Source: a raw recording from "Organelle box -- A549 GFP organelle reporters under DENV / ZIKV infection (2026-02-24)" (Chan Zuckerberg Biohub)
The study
Live human lung adenocarcinoma A549 cells, each well carrying one GFP-tagged organelle marker, were imaged in 3D every 6 h on a spinning-disk confocal in two uninfected wells, a Dengue virus well and a Zika virus well. The collection allows organelles and cell shape to be compared across conditions.

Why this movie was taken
It is one field of the Zika virus well D4, one of 9 fields filmed there with this marker; nobody chose it for what it shows. Left panel: GFP-tagged ATG101, a marker for autophagosome formation sites, as a maximum projection that may not span the whole cell depth, shown with gamma 0.7 and fixed contrast; the brightest parts can saturate. Right panel: label-free phase of the same field, one plane. There are 4 frames, at 0, 6, 12 and 18 h after the first; filming began a few hours after virus was added (exact delay and dose not given). Scale 0.352 µm per pixel. No channel reports which cells are infected. Cells can move, divide or detach unseen between frames; bleaching, drift and focus are uncorrected.

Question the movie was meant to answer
In a well given Zika virus, do the ATG101 signal and the cells' number, shape and texture change over 18 h, or stay the same, and how does this compare with the uninfected and Dengue virus wells?

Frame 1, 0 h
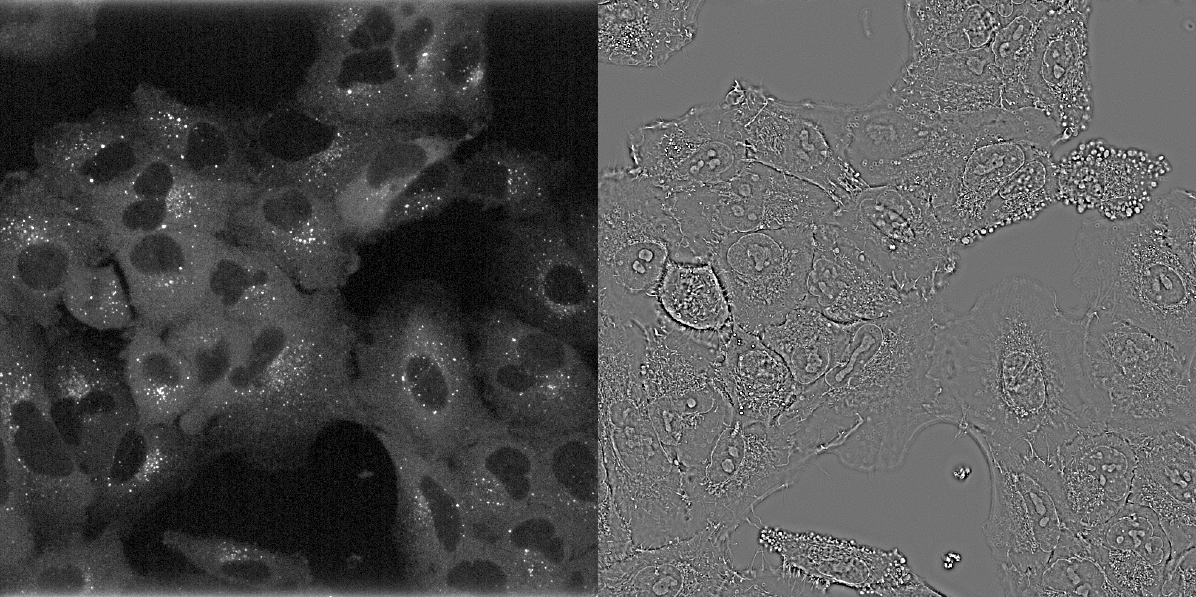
These A549 cells, an epithelial line from lung adenocarcinoma, carry GFP-tagged ATG101, a subunit of the ULK1 complex with ATG13 and FIP200. From other work, this complex moves from the cytosol to ER-associated sites and starts autophagosomes when mTORC1 is inhibited or stress signals arrive (PMC5869855, PMC11339336). Zika virus replicates on remodelled ER and has been reported to alter autophagy in other cells, so the experiment asks whether ATG101 redistributes as infection proceeds and whether the cells deteriorate.

At this first time, hours after virus was added, most cells look healthy: they form flat, joined patches covering about four fifths of the field, with clear nucleoli and thin lamellae spreading into open gaps. ATG101 is mainly diffuse in the cytoplasm and largely excluded from nuclei, with small puncta clustered beside many nuclei. The puncta probably include autophagosome initiation sites, but lysosomal autofluorescence or tag aggregates could contribute, and one time point cannot give flux. Cytosolic level and puncta number differ between neighbours, probably reflecting expression, thickness and cell state. A few cells are covered or edged with blebs, notably one at the patch edge and one beside the lower gap; an uninfected well also holds a bleb-edged cell at this time, so blebbing need not be viral or lethal. One cell in the left cluster is rounded and shows no clear nuclear outline, so it may be dividing or loosely attached. Without an infection reporter, none of this can be assigned to Zika; the frame is an early reference, not an uninfected baseline.

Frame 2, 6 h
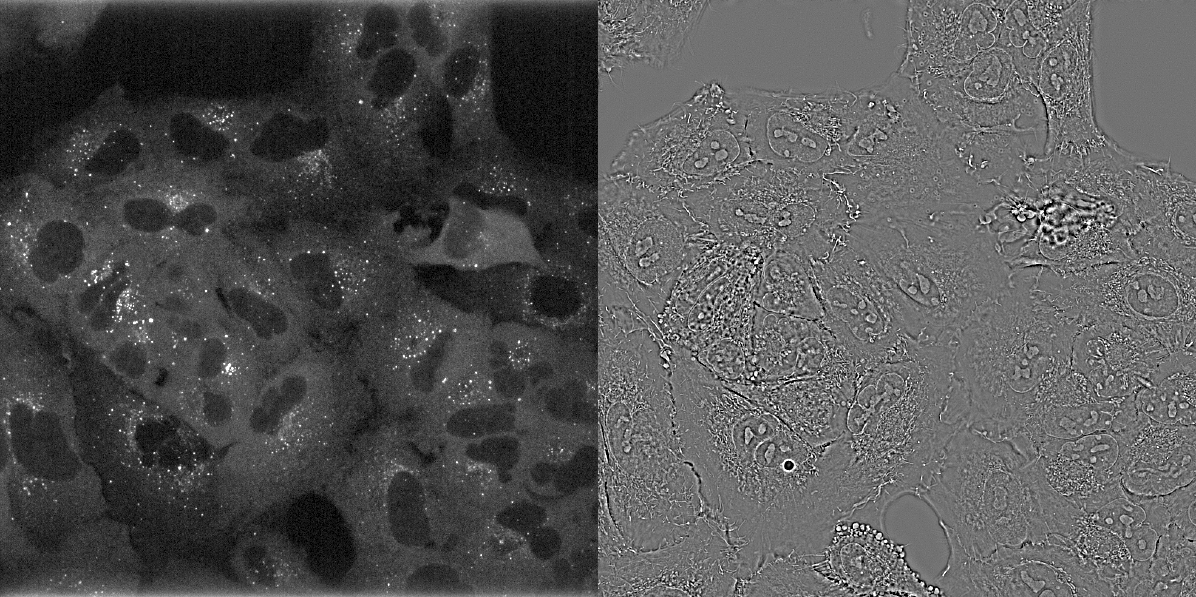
The A549 sheet is still spreading and closing its gaps, so these cells keep working adhesion and motility hours after virus was added. Flat cells now occupy the large central gap, the lower one has shrunk to a small opening, and cell cover has risen from about 81 to 91% of the field. Migration and spreading probably did most of this. Division may have contributed but was not caught: a granular cell with two slender nuclei lies where the rounded cell was, and whether these are daughters is unproven.

ATG101 remains largely cytosolic and excluded from nuclei, with puncta still beside them. Puncta per covered area barely change (about 22 to 23 per 1000 µm²), so there is no sheet-wide shift to puncta. A few cells in the crowded left cluster carry denser or brighter clumps, where phase also shows coarse granularity. Locally increased autophagosome initiation could explain this, as could crowding, lysosomal autofluorescence or tag aggregates.

The blebbed cell at the patch edge can no longer be identified with certainty. A rough, high-contrast mass now lies near its place, overlapping a compact cell with high diffuse ATG101, probably its former neighbour. Beside them a flat cell with dim ATG101 and a curved nucleus could be the blebbed cell re-spread, so its death remains unproven. The lower blebbed cell, probably the same one, persists, so blebbing here need not mean rapid death. Nothing yet points specifically to Zika.

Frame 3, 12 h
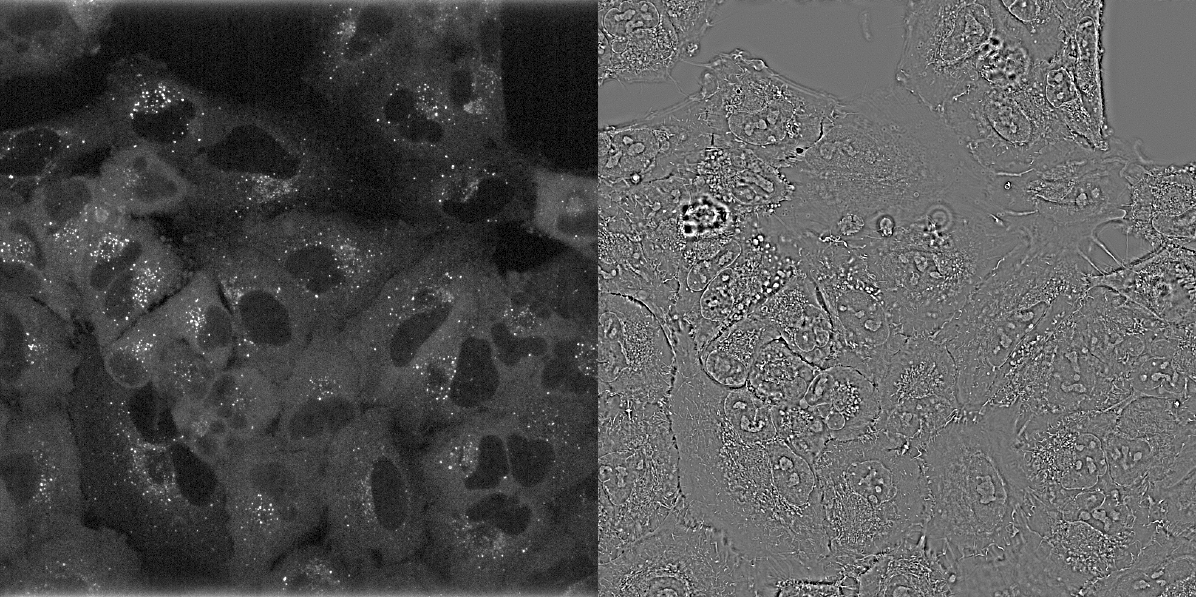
The A549 sheet keeps remodelling rather than collapsing: flat cells have closed the lower gap. A cell with a bristled edge at that site is probably the lower blebbed cell, now nearly free of blebs and joined to its neighbours, so it seems to have recovered rather than died. At the upper right a small opening has appeared, crossed by thin strands that probably mark retraction. It lies where the compact, high-ATG101 cell sat at 6 h; a cell with matching diffuse ATG101 now stands about 40 µm away at the right-hand edge, so that cell probably moved off and left the opening. The earlier rough mass is gone from that site. New rough masses appear in the left and upper clusters, and some left-cluster cells look rounder or beaded at their edges, suggesting local stress or dying material.

ATG101 is still mainly cytosolic, with puncta near nuclei, an unchanged overall density and no sheet-wide recruitment. In a few cells, puncta surround a patch beside the nucleus with less diffuse ATG101. Packed organelles probably exclude cytosol there; this could be Golgi or vacuoles, or the remodelled perinuclear ER known from Zika infection. A hint of this was already present at 6 h, and a similar rounded patch of puncta set against a nucleus occurs in an uninfected well at this time, so it is not evidence of replication.

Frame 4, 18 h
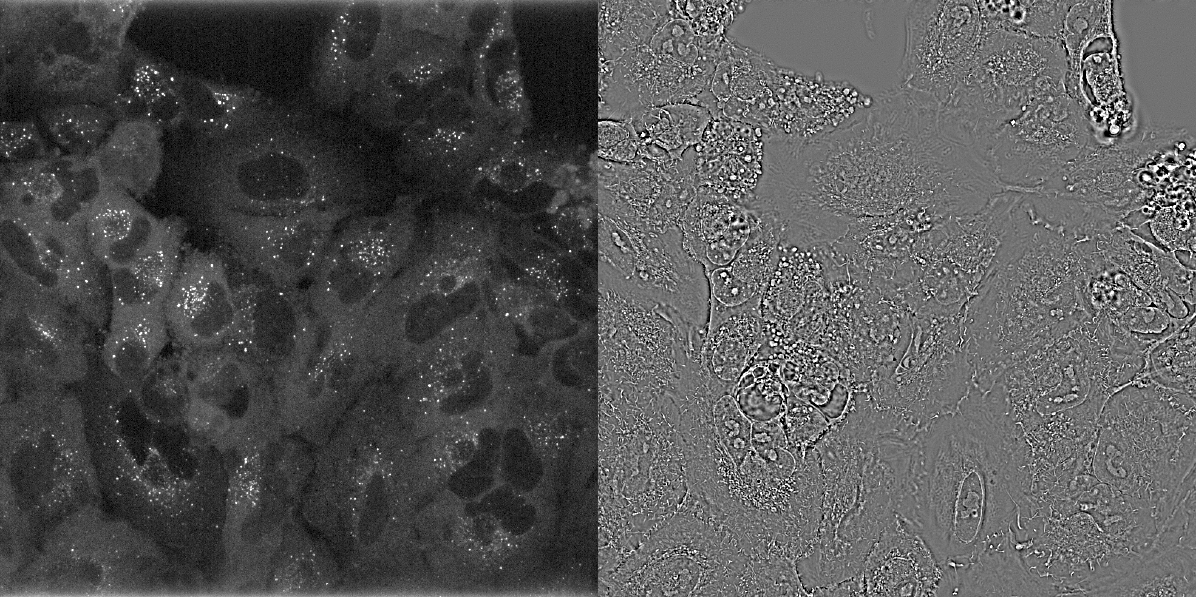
The A549 sheet now shows more local damage, although most cells stay flat and attached, and they have spread over the upper-right opening again. Bubbled, high-contrast material at the right-hand edge carries high diffuse ATG101 in its blebs, where the high-ATG101 cell stood at 12 h, so that cell has probably begun to die. Similar material lies along the narrow cell bordering the upper gap. An upper-left cell has pulled into a tapered, coarsely granular shape. Strongly textured material now covers about 7% of the field, up from 2%. Large rounded outlines fill part of the left cluster: one, about 16 µm wide, holds cytosolic ATG101 and puncta, which fits a rounded or engulfed cell, while a smooth, ATG101-poor crescent beside it looks more like a vacuole. Zika is known to cause vacuolation and death in other cells (PMC6971992), whereas A549 cells with intact RIG-I kept their confluency for six days after low-dose Zika infection (PMC7349056); crowding or phototoxicity could contribute.

ATG101 remains mainly cytosolic, with no sheet-wide recruitment. In several cells, especially in the left cluster, its puncta ring or fill a rounded zone beside a curved nucleus. Packed membranes probably press on the nucleus there. Zika replication compartments form beside the nucleus (PMC13517270), but uninfected cells in this experiment show a similar arrangement at 18 h, so a compact Golgi–centrosome region with lysosomes may be enough. The large flat cell's puncta have spread from one cluster to scattered spots around its nucleus, so reorganization differs between cells.

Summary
ATG101 is a subunit of the ULK1 complex. From other work, this complex moves from the cytosol to ER-associated sites to start autophagosomes when mTORC1 falls or stress rises (PMC5869855, PMC11339336). Zika remodels the ER, so infection could alter this system.

At 0 h, most A549 cells were flat and joined, with diffuse ATG101 excluded from nuclei and puncta beside them; a few cells were blebbed. By 6 h, spreading and migration had largely closed the gaps, while denser puncta appeared in some crowded cells. By 12 h, the lower gap was closed and the lower blebbed cell had probably recovered. A small opening had appeared where a high-ATG101 cell had probably moved away, and rough masses lay elsewhere. By 18 h that opening was covered again, but the high-ATG101 cell was probably breaking into blebs, and bubbled, granular or vacuole-like material was more widespread. Puncta in several cells ringed or filled a rounded perinuclear zone. Most cells stayed attached, and ATG101 never shifted to puncta across the sheet.

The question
This movie answers the question partly. ATG101 stays mainly cytosolic with perinuclear puncta; puncta per covered area rise only slightly, from about 22 to 26 per 1000 µm². Cell cover grows from about 81 to 96% of the field, so the sheet does not collapse; entry, exit and division between frames prevent a reliable cell count. Shape and texture change: cells spread throughout, while strongly textured material rises from about 2 to 7% of the field, mostly after 12 h.

A few fields from other wells allow a limited comparison. Cells also spread and closed gaps in two uninfected fields and one Dengue field. Puncta density fell over 18 h in the two uninfected fields (about 25 to 18 and 23 to 20), changed little in the Dengue field (22 to 21), and held or rose slightly in this and two other Zika-well fields. Strong texture rose in all three Zika-well fields, most here, but not in the uninfected or Dengue fields. This suggests more local damage in the Zika well. With one well per virus, fields that may overlap and no signal for infected cells, it cannot be attributed to Zika.

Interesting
1. Several cells hold a perinuclear zone ringed or filled by ATG101 puncta beside a curved nucleus (12 and 18 h). Uninfected cells show a similar arrangement, so a Golgi–centrosome region is a sufficient explanation, though a Zika replication compartment is not excluded in any one cell. I am fairly sure of the arrangement, unsure of its identity. Staining for dsRNA, NS3, Golgi and centrosome, in infected and uninfected cells, would test this.

2. Large rounded outlines in the crowded cluster at 18 h approach nuclear size. One contains cytosolic ATG101 and puncta, which favours a rounded, engulfed or overlapping cell; an ATG101-poor crescent beside it could be a vacuole. I am moderately sure the outlines are real, but not that they lie inside cells. Membrane dye, LAMP1 staining and frequent 3D imaging could distinguish these.

3. Lobed or closely grouped nuclei recur, with one conspicuous group at 18 h. They are also common in the uninfected and Dengue fields and present at 0 h, so they are probably a feature of this cell line or culture rather than a Zika effect. Failed cytokinesis, cell fusion, nuclear deformation or overlapping cells could produce them. DNA and membrane labels, with tracking every few minutes, would separate these.

